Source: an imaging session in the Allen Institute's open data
# One familiar picture nearly silences a patch of VIP cells in a running mouse

VIP interneurons of the visual cortex are best known for turning on when a mouse runs. The mouse in this session ran almost without pause for 75 minutes, nearly a kilometre. Yet the VIP cells in one patch of its cortex swung between strong activity and near silence all hour, and the best predictor of the swings was which of eight familiar photographs was being flashed. Two pictures kept nearly all the cells active. One shut nearly all of them down, however fast the mouse ran, and they needed six seconds or more to recover once it was gone.

## The circuit and the experiment

VIP cells are inhibitory neurons named for the vasoactive intestinal peptide they make. Other work has shown that they mainly inhibit somatostatin interneurons, which inhibit pyramidal cells and also inhibit VIP cells in return. Active VIP cells can therefore release pyramidal cells from inhibition. In primary visual cortex, VIP cells favour small stimuli (Dipoppa and colleagues, Neuron, 2018) and faint ones, and many are suppressed by high contrast (Millman and colleagues, eLife, 2020).

The cells described here lay in the lateral visual area, LM, which borders primary visual cortex. They were imaged eleven times a second with the calcium indicator GCaMP6f, in a four-month-old male. Three planes, each about 400 µm wide, held 41 cells: 22 at a depth of 75 µm, 14 at 150 µm and five at 300 µm. Activity is given as ΔF/F, the percentage rise in fluorescence above a cell's resting level. That level comes from the cell's quietest moments, so a value near zero does not rule out slow firing.

The mouse had been trained to lick for water when a picture changed, and had seen these eight pictures in 21 earlier sessions. This was its first passive session, with no water on offer. For an hour a picture appeared for 0.25 s every 0.75 s, with grey in between. Each picture repeated in a series of typically twelve flashes before another took over. There were 355 changes, and 198 flashes were omitted. Five minutes of grey screen came before and after, and a short film, shown ten times, ended the session.

I number the pictures from 1 to 8 by the activity they produced. In the Allen Institute's catalogue, picture 1 is image 85, and pictures 7 and 8 are images 61 and 62. The pictures themselves were not available to me. All measurements below come from this one session, and none of the proposed mechanisms was tested directly.

## 1. The cells agree about the pictures

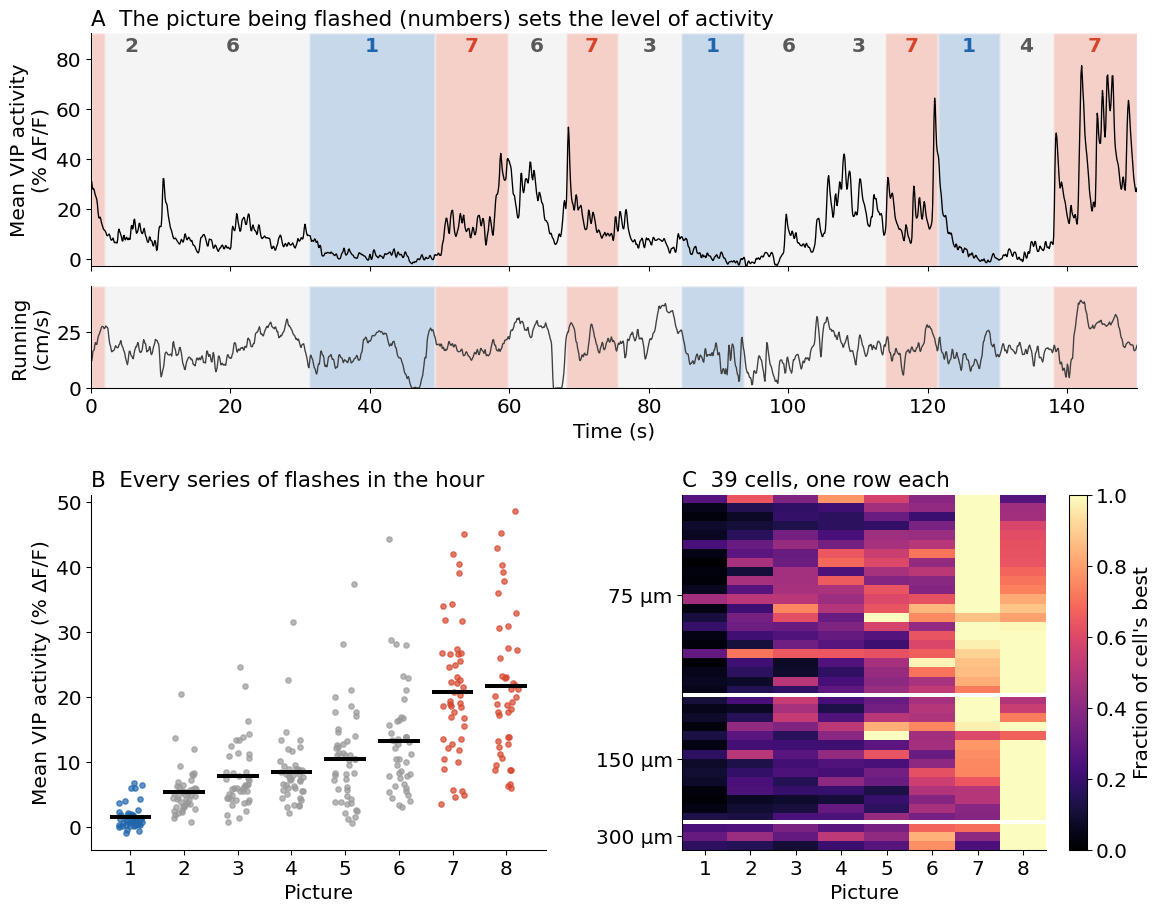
Each picture brought the population to its own level within about three seconds (panel A). Once it had settled, mean activity was 1.6% under picture 1, between 5% and 13% under the five middle pictures, and 21% and 22% under pictures 7 and 8. The average cell produced 4.9 large calcium transients a minute under the two strong pictures and 0.3 under picture 1, a sixteenfold difference. The strong pictures gave very variable activity from one series to the next (panel B). The quiet under picture 1 was dependable: none of its 44 series settled above about 7%.

The cells were close to unanimous. Of the 41, 39 distinguished the pictures better than chance. Of those, 37 were most active under picture 7 or 8, and 34 were least active under picture 1 (panel C). The picture preferences of two cells typically correlated at 0.77. The same picture came last, and the same two came first, in every quarter of the hour.

Picture 1 appears to suppress the cells, because they were much more active with no picture at all. Near the start of the session they stood roughly ten percentage points higher on plain grey than during picture 1. Near the end they averaged 21% on grey and under 1% during picture 1, and the five middle pictures also fell below grey, at 7% to 13%. The strong pictures exceeded the grey level early on and roughly matched it late. Grey periods and pictures were not interleaved, so these comparisons are rough.

The cells were not exact copies of each other. Their settled pattern of activity identified the picture on 69% of held-out flashes, against 27% for their mean level alone and 12.5% by chance. They also agreed less about the film. Thirty-two followed it reliably, but a cell's time course typically correlated at only about 0.2 with another cell's, against 0.6 with its own on other repeats.

The likely cause of the agreement is that VIP cells in one patch of cortex share their inputs, and so report some common property of the part of the scene that the patch sees. My guess is that picture 1 puts extended, high-contrast texture there, which recruits somatostatin cells, while pictures 7 and 8 put something fainter or more isolated there. If so, a patch looking at another part of the screen should rank the pictures differently.

## 2. Familiar pictures briefly excite the cells, on arrival and on departure

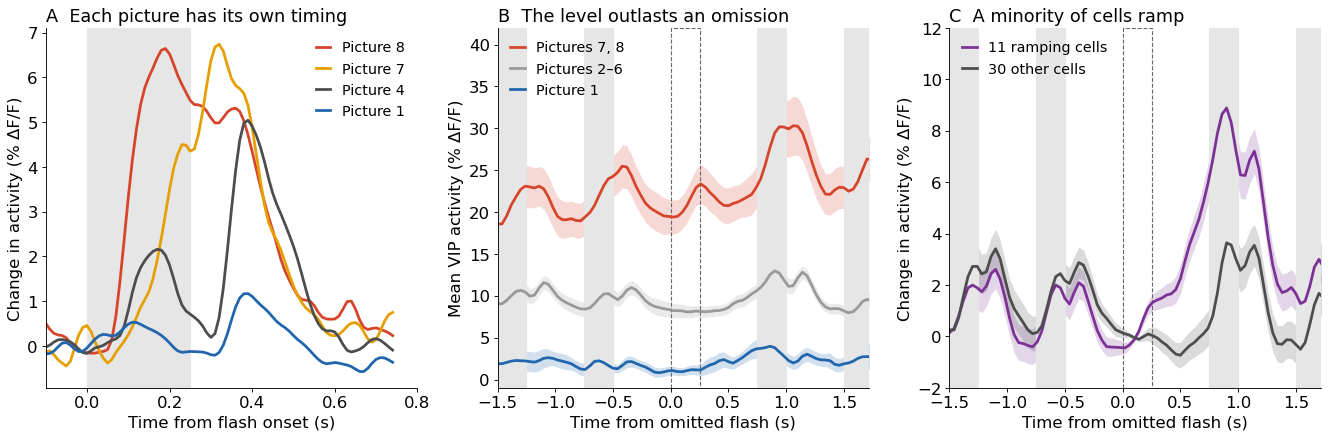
In mice performing this task, most VIP cells in primary visual cortex and area AL are suppressed by familiar pictures and ramp up between them. Strong flash-driven responses are typical of novel pictures (Garrett and colleagues, eLife, 2020). These LM cells partly fit that pattern, since late in the session most pictures held them below their grey-screen level. Their quick responses went the other way. Averaged over the familiar pictures, 35 of 41 brightened after a flash and none dimmed. Only two showed even a brief dip at its onset.

The timing depended on the picture (panel A; grey bars mark flashes). Picture 8 drove a prompt rise that was half complete at about 0.11 s and peaked at 0.19 s. Picture 7 reached the same height later, at 0.32 s. Pictures 2 and 4 had their main effect by disappearing, with a sharp peak at 0.39 s, or 0.14 s after the screen returned to grey. Even picture 1 produced a small offset response. Most cells gave both kinds of response: 30 answered the arrival of picture 8, 32 answered the departure of pictures 2 and 4, and 25 did both.

A change of picture added a little. The first flash of a new picture raised activity by 3.6 percentage points and the second by 2.0, a difference that was significant in about ten cells.

Pictures with larger onset responses also held higher sustained levels (correlation 0.91 across the eight). This fits a balance of excitation and inhibition that each picture tips differently, with the offset peak arising as inhibition is released or as offset-driven excitation arrives. One session cannot say whether the area, the passive viewing or this particular mouse explains why familiar flashes excited these cells.

## 3. The level survives a missing flash, and a minority of cells ramp

The level belonging to a picture persisted when the picture failed to appear (panel B above). At the end of an omission, after more than a second of identical grey screen, the population stood at 22% during series of the strong pictures and at 3% during series of picture 1. Just before the omission it had stood at 20% and 1%. Isolated calcium transients fell to half height in about 0.36 s, so a level that does not sag at all suggests continued firing. The transients also had slower tails, however, and lingering calcium probably contributes.

The well-known omission ramp was present in only 11 cells, or six by a stricter test. These climbed by about 5 percentage points before the next flash, while the other 30 stayed flat on average (panel C). Ramping was a stable trait of a cell, correlating at 0.74 between alternate omissions. It occurred in six of 14 cells at 150 µm and five of 22 at 75 µm, too small a difference to establish a depth effect.

Cells that ramped more also tended to be more active on the final grey screen than during the flashes, though the link was weak (correlation 0.35). The ramp may be a return towards the grey-screen state as inhibition fades, with no expectation required. Electrical recordings in the same task likewise suggest that ramps in visual cortex are an aftereffect of the last picture (Nitzan and Buzsáki, Science Advances, 2025).

## 4. Suppression outlasts the picture by seconds

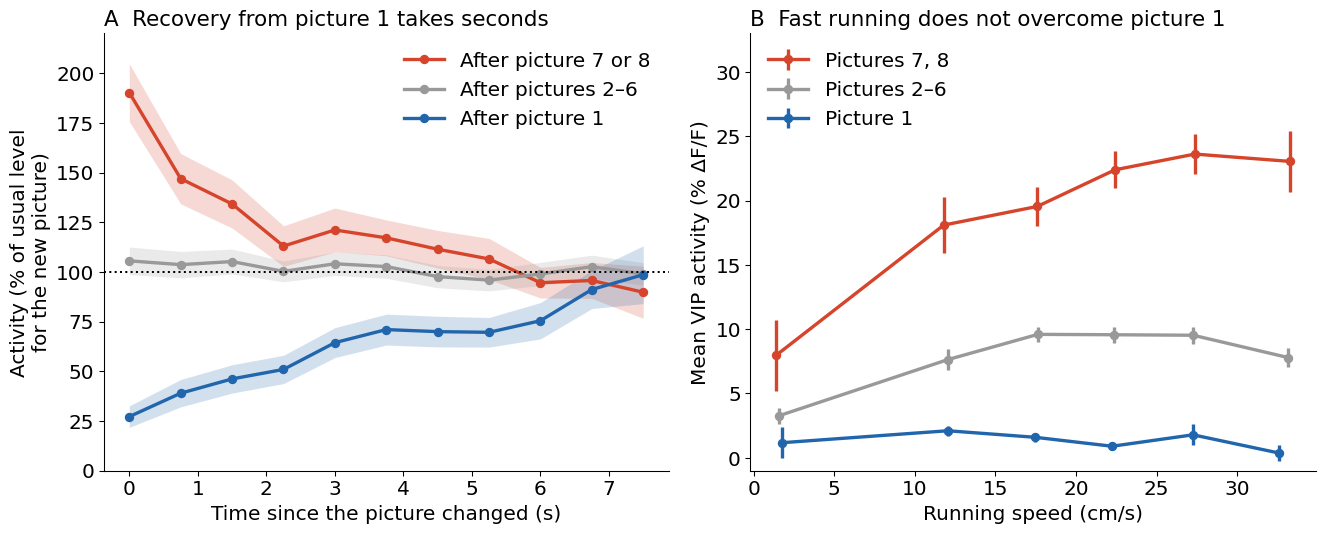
When picture 1 gave way to another picture, the cells did not rebound. They stayed low and recovered gradually (panel A). During the first 1.5 s they reached 36% of the activity that the same new picture produced after a middle picture. From 1.5 to 6 s they reached 61% (p = 0.001, 44 transitions), and 38 of the 41 cells shared the shortfall. After six seconds it was smaller and no longer significant. The effect appeared in both halves of the hour, and the figure rose only to 68% when running and pupil size were allowed for.

High activity left a shorter trace. From 1.5 to 6 s after a strong picture, the cells were at 113% of normal. Put another way, about two thirds of the deficit created by picture 1 remained in that window, against about a tenth of the surplus created by pictures 7 and 8 (p = 0.003). The cells were slow to climb from other levels too: after a middle picture, a strong one took about three seconds to build its full effect.

A simple slow decay of the indicator would prolong deficit and surplus alike, and would not explain why large transients came at only 55% of their usual rate in the same window after picture 1. The lag therefore probably lies in the cells or their circuit, although the indicator's weak response to slow firing may exaggerate the asymmetry.

Visual input kept arriving during the recovery. The quick rise after each flash was 86% of normal, a figure too uncertain to show whether it was spared or fell with the sustained level. One candidate mechanism for the lag is a slow inhibitory current in the VIP cells. Another is the mutual inhibition between VIP and somatostatin cells, which could let whichever side is winning hold its lead. Either would make disinhibition in this patch depend on what was seen several seconds earlier.

## 5. Running and arousal adjust the level, but the picture dominates

The mouse moved faster than 5 cm/s for 97% of the hour, at a median of 21 cm/s. Within this range, speed mattered little. The current and recent pictures predicted 32% of the flash-to-flash variance of population activity in held-out periods. Running predicted under 2% and pupil size about 6%.

The pictures did affect behaviour, even with nothing at stake. The mouse slowed to about 18.5 cm/s under picture 1, compared with 22 to 23 cm/s under the strong pictures. That slowing cannot explain the silence. At matched speeds of 20 to 25 cm/s, activity was 22% under the strong pictures and about 1% under picture 1 (panel B above). Nor can pupil size explain the ranking, since picture 7 went with the smallest average pupil and picture 8 with the largest.

The usual dependence on state was still there. On the 25 flashes of strong pictures when the mouse had almost stopped, activity fell by more than half, to about 8%. For a given picture, 35 cells were more active when the pupil was wider and 22 when the mouse ran faster, though weakly (median correlations 0.13 and 0.07).

Activity also varied with eye position. Under the strong pictures, it went from about 16% to 27% as the eye moved from one side of its horizontal range to the other. That would fit sensitivity to a local feature of the scene. But eye position also tracked pupil size (correlation 0.4), so it may be just another sign of arousal.

A plausible reading is that locomotion supplies a background drive that saturates at moderate speed, and that visually driven inhibition can override it. With so little rest, this session says little about the full difference between standing and running.

## 6. The population fluctuates together, with a faint map inside it

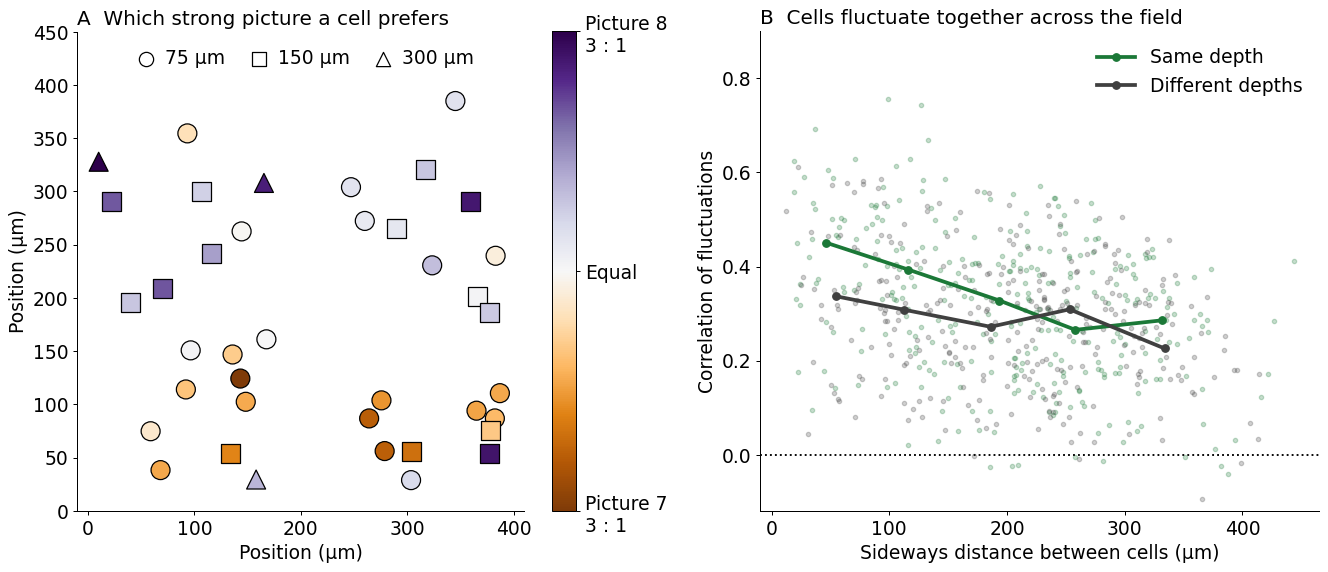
The cells also rose and fell together across repeats of the same picture (panel B). Among the 630 pairs in the upper two planes, 98% were positively correlated, with a median of 0.31 where time-shifted traces gave zero. The correlation declined gently from 0.36 for cells less than 75 µm apart sideways to 0.25 beyond 300 µm. Overall it was nearly as strong between depths (0.30) as within one (0.33), though the gap widened for cells within 100 µm sideways (0.33 against 0.42). Allowing for running, pupil, eye position, brain motion and recent pictures left the median at 0.29, so most of the shared fluctuation has a source that was not measured.

Where the cells disagreed, their position mattered (panel A). At 75 µm, 14 cells liked picture 7 best and seven liked picture 8. At 150 µm the counts were three and ten. The preference also shifted along one axis of the field (rank correlation 0.55), and depth and position each contributed when the other was allowed for. Each cell's leaning was stable between the two half hours (correlation 0.80). I noticed this pattern after the fact, in a single field, so it is tentative.

The sideways gradient may reflect the map of visual space, with cells a few hundred micrometres apart viewing slightly different parts of each picture. The depth difference could reflect different inputs or different VIP subtypes. The population seems to share a common drive over at least 300 µm, while each cell keeps much activity of its own.

## 7. Large events are rare, and the deepest cells fell quiet

Although the cells were broadly tuned, their large responses were sparse in time. Counting transients at least five times the noise, the median cell produced 2.1 a minute, and the busiest 9.3. A typical transient reached about 60% ΔF/F and was 0.6 s wide at half height. The median cell had one in fewer than 3% of flash cycles. These events are probably bursts of spikes, riding on smaller changes in firing that imaging cannot resolve singly. A strong picture made a burst more likely but was far from guaranteeing one.

The five cells at 300 µm were among the quietest. Together they produced 55 large transients in the first three minutes of grey screen, mostly from two cells, then only 17 in the whole hour of flashes. The pictures were not the cause, because these cells had fallen quiet about two minutes before the first flash. Both cells that failed to distinguish the pictures were among them, and one responded to nothing shown: flashes, changes, omissions or film. Both had been active at the start, so they were living cells. Shallower cells also slowed after the opening minutes, by two- to threefold overall, although two of them slowed more than fortyfold.

Deep VIP cells might need a stronger kind of arousal, such as that at the start of a session, than steady running provides. There were only five, however, and the onset of imaging or a drifting focus could also play a part, so this remains a guess.

## How far this can be trusted

The dependence on pictures is the firmest result. It was about six times larger in the cells than in the tissue around them. Flash-locked sideways movement of the brain averaged under 0.1 µm, and stray light from the screen changed the background by no more than about 1%. The result held without the seven small profiles that may be dendrites or axons. One further profile at 300 µm closely copied a cell at 150 µm and was left out as probably the same neuron.

Resting brightness rose or fell appreciably in 18 cells over the hour, by up to about twofold, most likely because the focus drifted. I therefore draw no conclusions about slow learning or habituation. The 23 steadier cells had the same weakest and strongest pictures.

Somatostatin and pyramidal cells were not recorded. If the known wiring applies, this patch of LM was disinhibited during some familiar scenes and held under inhibition during another, and for seconds afterwards, while the mouse ran on much as before. An average over all eight pictures would have hidden that.

